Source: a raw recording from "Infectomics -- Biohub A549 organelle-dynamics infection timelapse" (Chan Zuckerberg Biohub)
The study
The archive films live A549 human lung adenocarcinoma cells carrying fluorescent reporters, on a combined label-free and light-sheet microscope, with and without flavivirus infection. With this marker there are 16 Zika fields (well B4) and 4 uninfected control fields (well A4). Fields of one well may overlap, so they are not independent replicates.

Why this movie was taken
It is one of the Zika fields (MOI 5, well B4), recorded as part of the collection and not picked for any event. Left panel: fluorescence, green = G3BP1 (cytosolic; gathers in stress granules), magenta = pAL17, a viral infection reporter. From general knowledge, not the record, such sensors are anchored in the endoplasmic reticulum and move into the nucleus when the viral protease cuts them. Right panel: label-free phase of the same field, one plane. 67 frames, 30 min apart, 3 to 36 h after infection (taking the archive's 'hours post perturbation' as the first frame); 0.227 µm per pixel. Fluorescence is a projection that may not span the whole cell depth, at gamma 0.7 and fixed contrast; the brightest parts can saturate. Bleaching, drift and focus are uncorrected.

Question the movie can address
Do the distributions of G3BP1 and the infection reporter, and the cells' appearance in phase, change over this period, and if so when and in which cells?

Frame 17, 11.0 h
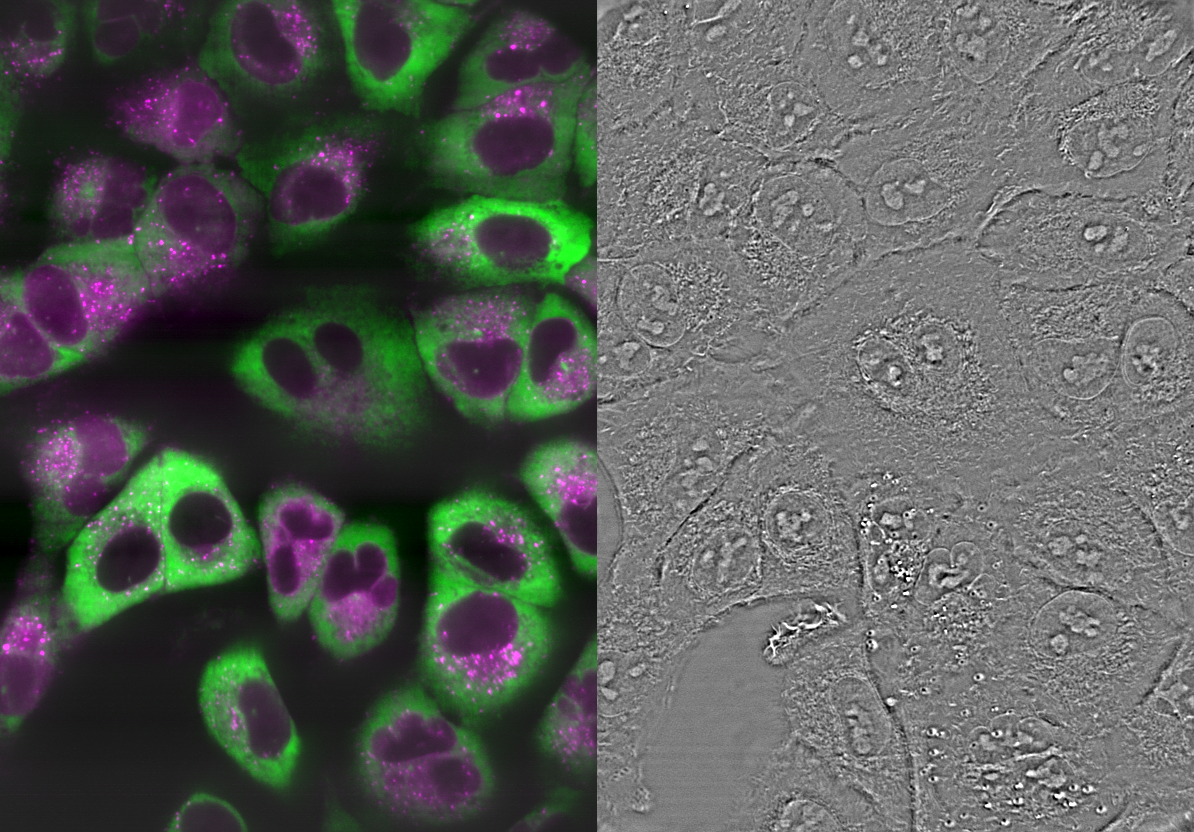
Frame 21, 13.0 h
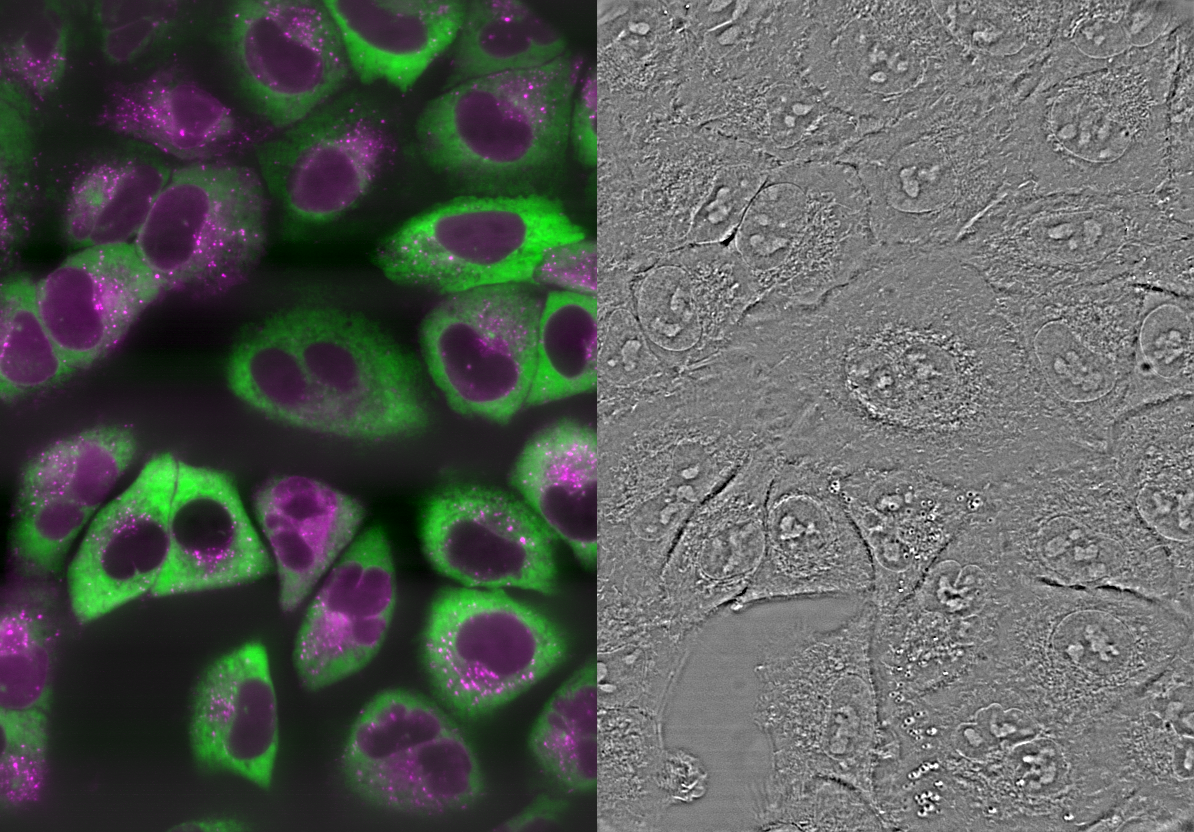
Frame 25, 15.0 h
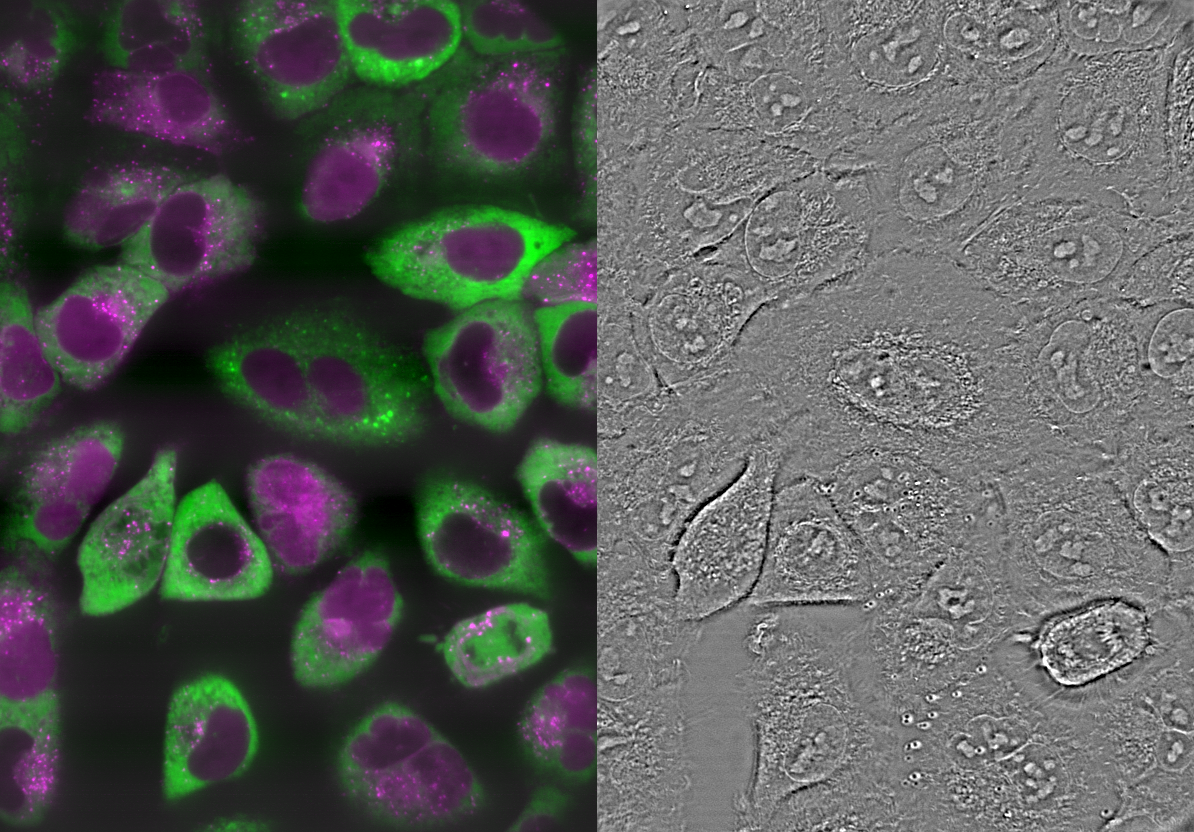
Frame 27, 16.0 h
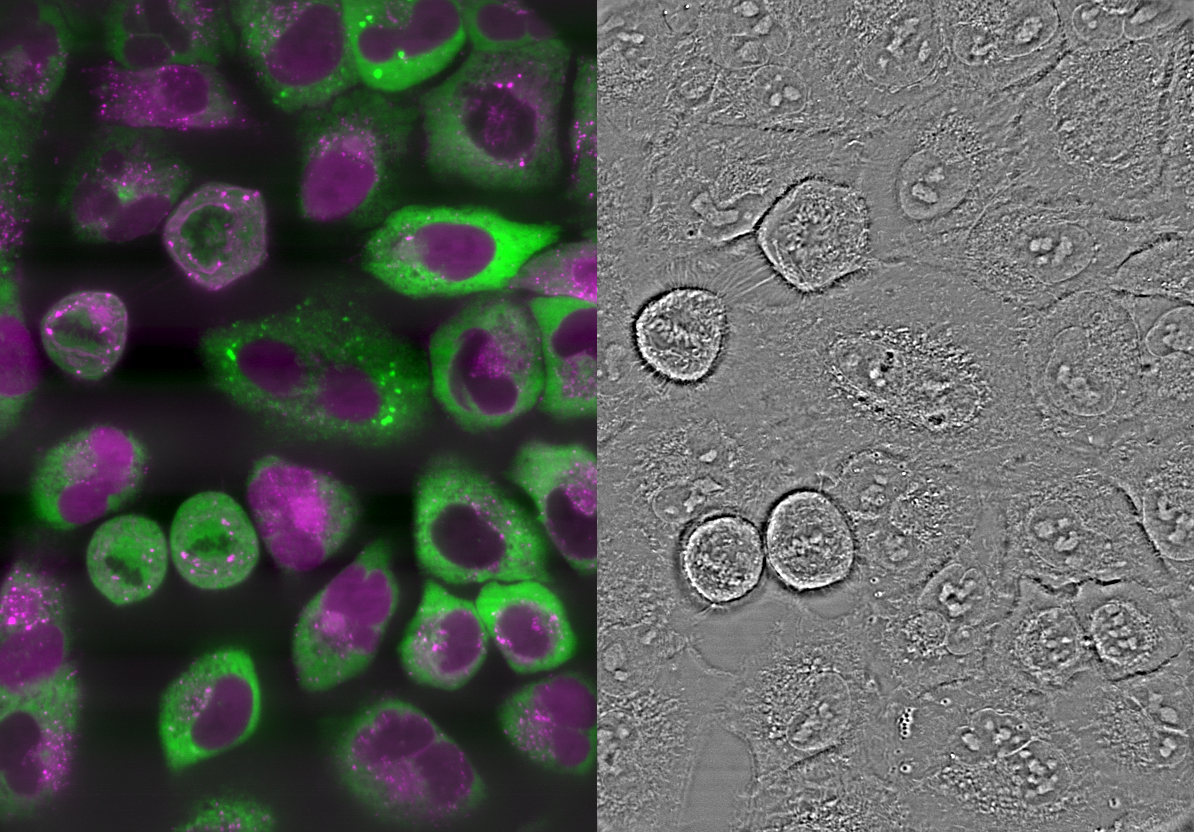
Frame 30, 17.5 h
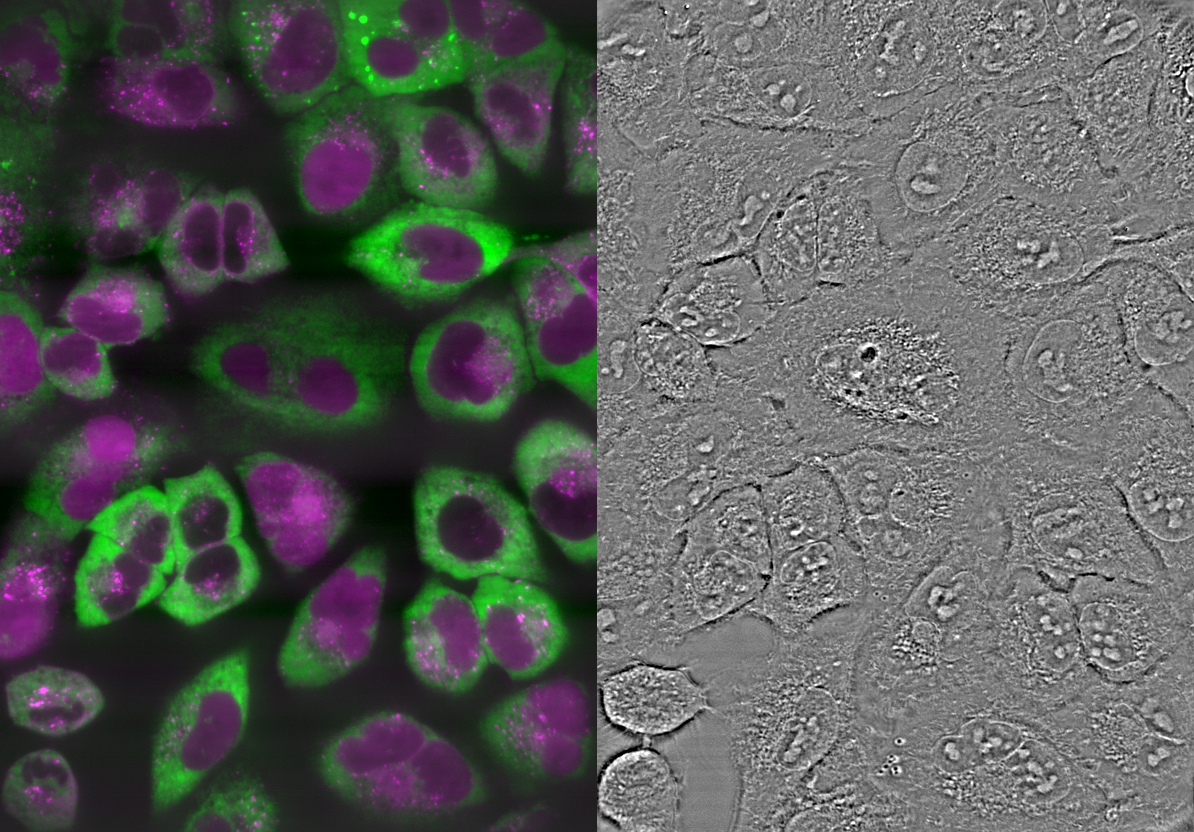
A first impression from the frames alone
A body in the nuclear indentation changes from reporter-rich to G3BP1-rich, swells and then disperses. Seen: at 11-16 h a reporter-rich patch fills the notch between nuclear lobes. By 22.5-25.5 h the patch in the same notch is smooth and dominated by G3BP1. It enlarges at 26-27.5 h and disperses by 29 h, after which the cell shows scattered foci. It is smoother and larger than the stress granules in the same field. Established: flaviviruses build juxtanuclear ER replication sites, and G3BP1 has been reported to associate with Zika components. Inference: this could be a maturing viral compartment that recruits G3BP1, an aggresome or centrosomal organelle cluster, or simply thicker cytoplasm in the notch.

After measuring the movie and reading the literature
Stress protein briefly fills a nucleus-hugging body
In one closely measured Zika-infected cell, a patch beside the nucleus that at first held little of the stress-granule protein G3BP1 filled with it for about six hours, swelled and then lost it again; two other measured cells also filled, but only one of those emptied.

Untested first: nothing here marks viral RNA, viral protein, Golgi or centrosome, so the body's identity and any cause are inference. My automatic screens did not separate infected from uninfected fields (late tracks 16, 12, 20 against 13, 16), so no frequency or infection-specificity is shown by count.

The first reader's sequence is real in the target cell. At 15-18 h the hollow beside the nucleus is reporter-rich, with G3BP1 at about half the cytosolic level. G3BP1 rises from about 20 h, jumps at 23 h and peaks near three times cytosol at 25.5 h. The body becomes smooth and swells from 7 to 47 µm² by 27 h, with phase granules at its rim. It reaches cytosolic level at 28.5 h and is G3BP1-poor again half an hour later. Reporter stays enriched, declining overall with a rise of about 20% at f40-45. So a standing site gains and loses G3BP1; the labels do not swap.

Changing thickness could give that 20%, not a ratio going 0.5, 3, 0.7. Saturation and bleed-through are excluded. The fluorescence is a projection that may miss part of the depth, so a body moving in z could seem to fade. In the target, stable cytosolic and nuclear signal makes this unlikely; in the 001001 cell it remains possible.

Three cells, chosen by eye, were measured. All three filled. Two of three went from full to empty, and only the target shows exclusion before and after. One of the others died; the other re-formed its body. A fourth, not measured, kept its body to the end. All infected fields share one well. By eye I saw none in two uninfected fields.

Scattered foci in the target are present before filling (mean 6.0), scarcer at f41-46 (2.2) and return as the body empties (10.2). This is not a rule: the correlation is weaker in two cells, and in 001001 seven to eight foci coexist with a full body, as foci do in the persistent-body cell.

The favoured reading is G3BP1 gathering at a remodelled juxtanuclear ER site, perhaps viral (0.45). A large stress granule or an aggresome remains possible.

Nearest in print is PMC6613768, with G3BP1 at Zika dsRNA in fixed Huh7 cells; PMC10830107 reports no such enrichment in A549 replication organelles, and published main compartments are 50-300 µm², slightly larger than this body. What is left as new is the filling and emptying over time. The record has no analysis. Stains at peak and after emptying, beside an inert cytosolic fluorophore and in independent wells, would decide.

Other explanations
1. Thicker cytoplasm: 0.05 for the target. For: reporter rises about 20% at f40-45; thick wedges give the detector's control hits. Against: same notch 0.5, 2.95, 0.7.
2. Large or coalesced stress granule at the centrosome/Golgi, unrelated to a viral site: 0.3. For: fewer foci while the target body is full; the 001001 body re-forms as granules at f44. Against: smooth texture and swelling to 47 µm² in the target.
3. Aggresome or degenerating organelles in a failing cell: 0.15. For: one cell dies by f47-48, another is vacuolated, the persistent body sits in a shrinking cell. Against: the target empties and is alive at f64.
4. Focus, z-motion or projection: 0.05 for the target, higher (about 0.3) for the 001001 emptying, where the body lies over the nucleus. Against for the target: cytosolic and nuclear intensities change little across the transition and the rise and fall span many frames.

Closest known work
Nearest: PMC6613768 (opened, passages): fixed Huh7 cells, 1 day of Zika; G3BP1 colocalises with dsRNA, partly NS5, and co-purifies with replication complexes. Same: G3BP1 at Zika replication sites. Left as new: the filling and emptying in time in a live cell; our site has no viral marker.
PMC10830107 (opened): A549 RL-KO, Zika 24 h; 10% of cells with stress granules, viral RNA depleted from them, 'G3BP1 did not enrich in viral ROs'; eIF4A inhibitors drive G3BP1-viral RNA condensates. Same virus and parental cell line; differs: fixed, enrichment only under drug.
PMC10754076 (opened, passages): live Zika perinuclear main replication compartments, 50-300 µm². Same place; our body is slightly smaller; no G3BP passage returned.
PMC13387004 (opened, passages): delayed G3BP1 recruitment to hepatitis C Core on lipid droplets by phase separation. Different virus and organelle.
PMC8857493 (not opened; abstract opening): flavivirus-induced granule disassembly through VCP. Oscillating granules in hepatitis C: recalled only, not found by the search.

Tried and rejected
- First body measurement: nucleus mask swallowed the early patch and foci counts picked up cell edges (9-11 at f47-50, which does not show the dip); redone in a check, which itself searched a smaller area at f47-52.
- Three automatic screens did not separate infected from control; no frequency claimed.
- Foci reciprocity as a general rule, rejected: Spearman -0.45 (10 frames, 003003 cell 1) and -0.63 (13 frames, 001001); 001001 has 8 foci at f36 with body 3.35 and 7 at f44 with body 3.75; in 003003 cell 2 foci coexist with the body; some ringed foci lie at cell edges.
- Pure dilution as the cause of swelling, rejected: integrated excess first rises fourfold, then falls.

